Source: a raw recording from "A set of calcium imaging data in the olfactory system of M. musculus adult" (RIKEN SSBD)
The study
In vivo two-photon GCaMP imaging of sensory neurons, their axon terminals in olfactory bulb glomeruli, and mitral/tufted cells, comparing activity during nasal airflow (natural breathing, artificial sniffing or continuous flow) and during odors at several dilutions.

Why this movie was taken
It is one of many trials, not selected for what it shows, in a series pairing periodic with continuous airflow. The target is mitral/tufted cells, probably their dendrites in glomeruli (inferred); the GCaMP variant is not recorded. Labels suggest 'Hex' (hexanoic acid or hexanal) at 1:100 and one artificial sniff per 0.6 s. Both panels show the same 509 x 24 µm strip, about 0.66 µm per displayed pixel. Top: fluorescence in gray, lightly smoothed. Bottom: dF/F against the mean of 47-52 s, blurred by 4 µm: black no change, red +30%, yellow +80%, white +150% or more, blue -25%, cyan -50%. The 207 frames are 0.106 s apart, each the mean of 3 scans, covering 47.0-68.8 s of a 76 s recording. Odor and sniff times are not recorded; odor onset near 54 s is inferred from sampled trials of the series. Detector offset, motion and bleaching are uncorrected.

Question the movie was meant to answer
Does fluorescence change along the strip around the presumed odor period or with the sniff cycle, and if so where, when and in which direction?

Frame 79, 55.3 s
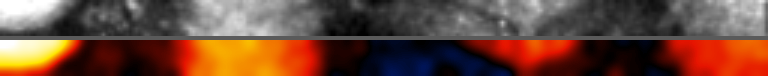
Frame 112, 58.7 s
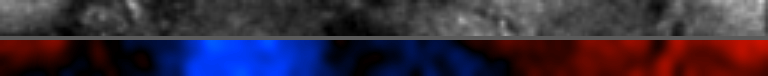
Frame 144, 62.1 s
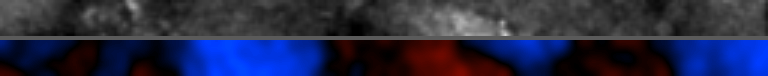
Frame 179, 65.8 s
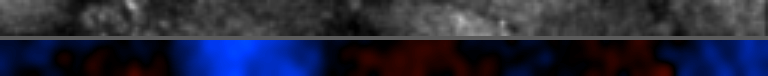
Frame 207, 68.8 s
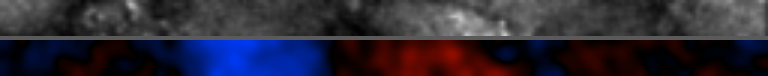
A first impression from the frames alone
A brief odor response turns into long suppression that also removes the airflow rhythm. Frames and kymograph: regular pulses of about 0.6 s before odor, about 1 s of strong signal from 54.6 s, a weak shoulder to about 56.2 s, then a continuous deficit to 68.8 s (about -20% at the end) with almost no pulses. Neighbouring units keep or regain their rhythm under the same imaging, so a shared optical cause is unlikely. Inference: the odor switches this glomerulus into a low-output state that outlasts the odor and gates off airflow input. The notes say two continuous-airflow trials kept pulsing here during odor, so preceding pulsed airflow may set the outcome. Candidates are presynaptic GABA-B inhibition or adaptation of sensory axons, interglomerular inhibition, or depolarization block; block fits poorly with calcium staying below rest for over 10 s.

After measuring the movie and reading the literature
Strong odor silences one glomerulus and its airflow rhythm
In a mouse olfactory bulb, one glomerulus that pulsed with every artificial sniff answered a strong odor for about one second, then fell below its resting level and largely stopped following the sniffs until the recording excerpt ended about eight seconds after the odor seemed to stop, in both of the two trials with sniff-like airflow.

The cause is untested: sensory input was not imaged, inhibition was not blocked, and airflow mode was not interleaved at a measured dose. What follows is one glomerulus in four trials.

Mitral and tufted cell dendrites in many glomeruli brighten with each sniff of clean air. This glomerulus pulses at 1.67 Hz before odor, with an amplitude of 17% of its mean. Odor drives it hard for about a second; it falls below baseline at 56.2 s, while two other regions go on answering all ten odor pulses until about 60.5 s. The silence therefore begins during the odor and lasts at least eight seconds beyond it. The mean settles about 20% down on the dF/F scale, about twice that in the gray panel. The rhythm drops to 7-35% of its former size, more than the mean does, and starts to return late. Three neighbours keep full rhythm, the deficit stops at the glomerulus edge, and drift is negligible, so optics or averaging do not explain it.

Both periodic trials show this (2 of 2), and the later-numbered one starts from a normal baseline. In both continuous-airflow trials the glomerulus follows every odor pulse, so early shutdown is seen in 0 of 2; yet it then drops and stays about 13-14% down on the dF/F scale (4 of 4 trials show lasting loss). The reader's link to airflow thus concerns only the early shutdown and the larger late loss. Trials were probably run in blocks, and pulses in one region were twice as large in periodic trials, so dose may differ.

I lean towards adaptation or silencing of sensory neurons, at about 45%. Tonic and airflow-driven activity seem lost together, the post-odor level is similar from different starts, and odor and mechanical responses share a cAMP route. Against it, the most strongly responding glomerulus keeps its small rhythm, and two others that respond well also do. Normal sensory neurons kept firing in the study that showed silencing. Inhibition in the bulb is a serious rival (about 30%), helped by reversible suppression in one neighbour during odor.

The nearest paper I opened reports post-odor suppression of odor-excited glomeruli in awake mice (PMC13066794). What remains is the shutdown during odor, the lost airflow rhythm and the contrast between airflow modes. Lecoq 2009, which I could not open, may cover the first, and the likely source paper may plot all three.

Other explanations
1. Inhibition within or between glomeruli, or presynaptic GABA-B (about 30%). For: G4 rhythm drops to about 45% during odor and returns, several regions share a dip near 61 s, and the loss is glomerulus-specific rather than scaled to drive. Against: it outlasts odor by at least 8 s in G2 only.
2. Afterhyperpolarization or adaptation of mitral/tufted cells, or synaptic depression (about 15%). For: M/T output can adapt more than input (PMC8474650). Against: with similar first peaks (165, 172 periodic; 153, 161 continuous) shutdown occurs in only one mode, although periodic peaks are some 7% higher.
3. Odor held in the nose, or a larger dose per pulse, blocks the most sensitive sensory neurons (about 8% alone; could add to the main explanation). For: G5 pulses are about twice as large in periodic trials (26.5 against 13). Against: G6 pulse peaks and troughs are alike in both modes (partly saturated), G5 returns to baseline within 1 s.
4. Depolarization block of M/T cells themselves (under 2%).
5. Motion, focus, bleaching, averaging or display (under 1%). Frames are means of 3 scans (0.106 s), which weakens a 0.6 s rhythm slightly and equally everywhere. One plane and a 24 um strip were sampled, so other parts of the glomerulus are unknown. The excerpt ends at 68.8 s, so recovery time is unknown.

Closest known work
NEAREST OPENED: PMC13066794 (selected passages): glomerular M/T dendrites in awake mice; odor-excited glomeruli are suppressed after odor. Same: suppression outlasting a 5 s odor. Left as new: shutdown during the odor, the accompanying loss of airflow rhythm, and the contrast with continuous airflow, none found in the passages read.
PMC6666444 (Lecoq 2009; not openable; known through PMC4585128): fast, peripheral adaptation of glomeruli during high-concentration odor. It may contain the early shutdown; details unchecked.
PMC4585128 (opened): habituation after 30 s odor reflects reduced peripheral input. Differs: measures later odor responses.
PMC8059884 (opened): suppressive M/T calcium responses accompany reduced glutamate; sensory adaptation is one named cause.
PMC8474650 (opened): M/T output adapts more than input; 18 of 500 glomerular measurements changed polarity on repeat.
PMC7198493 (opened): odor or mechanical stimuli silence OMP-knockout sensory neurons after a burst; controls keep firing.
PMC13116878 (opened): basal glomerular activity depends partly on airflow-driven sensory spiking.

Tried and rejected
Bleaching, drift, focus: rejected. Gray-panel black level as the source of the effect: rejected, since the dF/F panel shows the same loss of mean and rhythm in 2 of 2 periodic trials. Rhythm merely scaling with mean: rejected (amplitude/mean 0.17 to 0.02-0.09). Complete abolition of rhythm: rejected. Suppression only after odor: rejected for periodic trials. Lasting loss of mean specific to pulsed airflow: rejected (2 of 2 continuous trials show it). Loss scaling with odor drive across glomeruli: not supported (G1, G4 and G5 keep rhythm). Ten literature searches found no report of this exact combination.

